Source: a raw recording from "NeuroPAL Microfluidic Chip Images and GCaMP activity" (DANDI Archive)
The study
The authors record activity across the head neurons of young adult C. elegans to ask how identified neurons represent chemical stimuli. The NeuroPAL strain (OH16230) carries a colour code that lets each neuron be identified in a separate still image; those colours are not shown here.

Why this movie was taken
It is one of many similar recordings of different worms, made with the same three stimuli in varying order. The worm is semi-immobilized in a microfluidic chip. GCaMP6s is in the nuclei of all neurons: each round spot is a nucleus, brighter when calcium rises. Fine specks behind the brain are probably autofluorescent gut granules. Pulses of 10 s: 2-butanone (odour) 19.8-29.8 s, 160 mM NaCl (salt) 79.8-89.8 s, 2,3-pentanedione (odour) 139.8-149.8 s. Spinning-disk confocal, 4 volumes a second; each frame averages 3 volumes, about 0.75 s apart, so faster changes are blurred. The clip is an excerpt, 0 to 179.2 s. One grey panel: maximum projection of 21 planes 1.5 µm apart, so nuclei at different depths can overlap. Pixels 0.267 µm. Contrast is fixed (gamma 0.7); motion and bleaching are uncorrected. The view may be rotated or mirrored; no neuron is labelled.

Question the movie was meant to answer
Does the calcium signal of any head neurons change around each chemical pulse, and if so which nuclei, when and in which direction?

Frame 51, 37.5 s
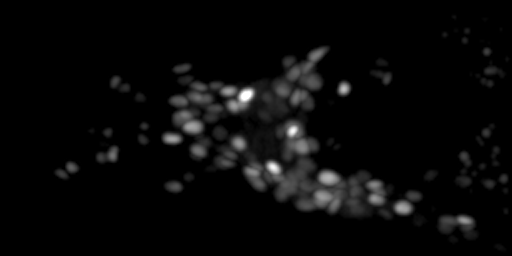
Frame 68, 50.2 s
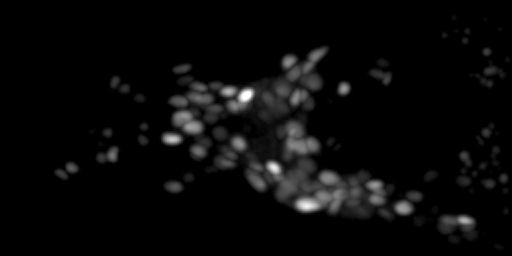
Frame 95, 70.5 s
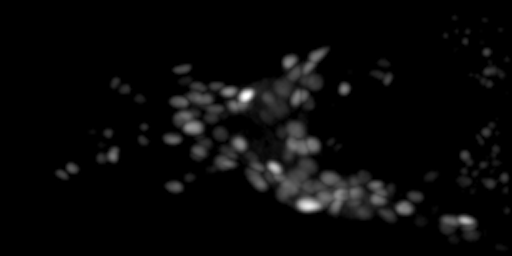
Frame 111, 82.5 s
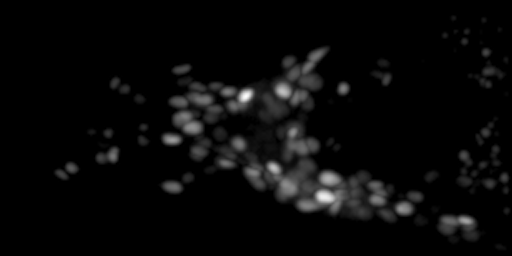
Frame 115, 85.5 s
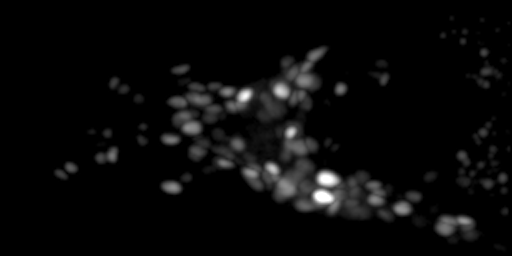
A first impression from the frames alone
Delayed flare of the salt-activated nucleus about 7-8 s after each odour is removed. Frames: the lower mid-ventral nucleus, driven to saturation by salt, sits at the same place relative to its upper neighbour as the spot that brightens modestly at about 36-40 s and again near 158 s. Those times are roughly 6-10 s after butanone and about 8 s after pentanedione removal, well after the first OFF rise of the upper nucleus. At 37.5 s the upper dorsal nucleus, also salt-activated, brightens too; at 158 s that is not clear. At 158 s the flare coincides with a second rise of the upper nucleus. Inference: a similar delay after two different odours suggests a late second stage of the OFF response, such as recurrent network excitation, or a shared cue in fluid switching. The notes recorded each flare as an unnamed neighbour and did not link them to each other or to the salt cell.

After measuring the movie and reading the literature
Salt-responsive nucleus flares seconds after odours end
In one worm, a nerve cell that responds strongly to salt also brightened modestly, peaking about 7 to 8 seconds after each of two odours ended; cells with a similar salt response in other worms did this after some odour pulses but not most, so it could be a weak, slow odour-removal response or chance activity.

The first reader saw a salt-activated nucleus flare late after both odours were withdrawn. In this worm it does, in two of two removals. The lower mid-ventral nucleus is flat through butanone, jumps by about two thirds at 36-38 s, and rises by about half at 155-158 s after pentanedione. Half-rises come 6.5 and 5.4 s after the nominal pulse end, peaks at 7-8 s.

The later spot is displaced more than its neighbours predict, but the nucleus itself drifts smoothly to that place, through the salt response. It is very probably one cell; a single projection cannot settle depth.

Several details need correcting. The brightest spot at 158 s is a neighbour suppressed by every stimulus. The salt cell also rises at 44-45 s and blips at 139 s, before the pulse. The nucleus behind the ring gap cycles by itself and starts earlier.

Does it repeat? A test fixed to the claimed delay failed: 12 removals in six salt-ON, otherwise quiet nuclei of five other worms showed no excess (combined p = 0.77). A wider window, chosen after seeing traces, was less negative: late rises after pentanedione in two of five other worms, both recorded on the same day with the same order as this one, and none in the three with other orders; combined p = 0.038 over 18 removals, with few independent surrogate windows. Rises after both odours occur in none of the three other worms where this could be tested. In other2 and other3 butanone itself activated the candidate cell strongly, which hides any late rise and also makes its match to this nucleus doubtful. Candidates were chosen by salt response, not identity.

There is a precedent. ASEL, a salt neuron, responds to benzaldehyde removal with a slow peak averaging 5.46 s, needing AWC and peptide release (PMC4577979). The timing is similar. Against a direct copy, the AWC-like neighbour recovers after the salt cell's rise following butanone. Recurrent excitation has little support, since the upper nucleus' second peak follows the salt cell's.

What is seen is a late flare in one cell. A slow odour-OFF response (about 45%) and chance activity (about 40%) are not separated; cause, identity and mechanism are untested. The source paper was unavailable. Reading this nucleus' identity from the NeuroPAL still and aligning its 3D trace to odour removal in all worms would decide it.

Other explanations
A. Ongoing or state-linked transients that happened to fall after odour removal (about 40%). For: events at 44-45 s and 139 s, the latter before the pulse; small bumps away from odour-OFF in other4, other5 and the upper salt nucleus; failed fixed-window repeat. Against: L is flat 0-35 s and nearly flat 105-137 s; the wider-window pentanedione rises in 3 of 3 same-order worms.
B. Recurrent network second stage, as the first reader suggested (about 5%). For: U's second peak near 157 s. Against: L's half-rise (155.2 s) precedes U's second (156.9 s); at 37.5 s U is falling (r = -0.54); D rises in one episode and not the other. Not tested with mutants.
C. Fluid-switch, pressure or flow cue (about 5%). For: it would follow different odours. Against: absent in most other removals; no jump in image shift at the flares. No buffer-to-buffer control in these movies.
D. Overlapping nucleus, or spillover in the projection (about 3%). For: displacement exceeds neighbours. Against: smooth drift of the resting nucleus under the flare and compact spots.
Other, about 2%.

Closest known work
PMC4577979 (opened at passages; eLife 2015), the nearest: ASE neurons respond to benzaldehyde removal, ASEL peaking on average at 5.46 s against 1-2 s for other cells; ASEL depends on AWC and peptide release, not unc-13; AWB is a secondary OFF cell driven by AWA. Same: salt-type cell, odour removal, late peak. Different: odour, 2-min pulse, identified cells, averaged over animals. Left as new: only the two odours and short pulses, and only if the cell is ASE and the response is real, neither shown.
PMC13661047 (opened at passages; eLife 2026): whole-head nuclear recordings classify ON/OFF sensory and later command/motor clusters, sensory maxima within 15 s. Different: bacterial stimuli; no late salt-cell flare in passages read.
PMC8429449 (not opened; abstract): ASE and ASH salt responses; no odour removal mentioned.
PMC8367385 (opened): no match for these stimuli.

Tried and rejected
Bleaching (the rises go against the decay), image jump and saturation do not make the flares. Three-frame averaging blurs onsets by about 0.75 s but cannot create a 2-6 s rise. The maximum projection can mix depths; drift tracking makes another cell unlikely but cannot exclude it. The excerpt limits baseline to 20 s and leaves few independent surrogate windows. The all-nuclei survey (main L detected as positive control) gave hits that are mainly not counterparts: slow cells in other4 that drop in odour and recover, and one salt-suppressed cell each in main and other2; weaker hits in other4, other5 and other6 were not pursued.

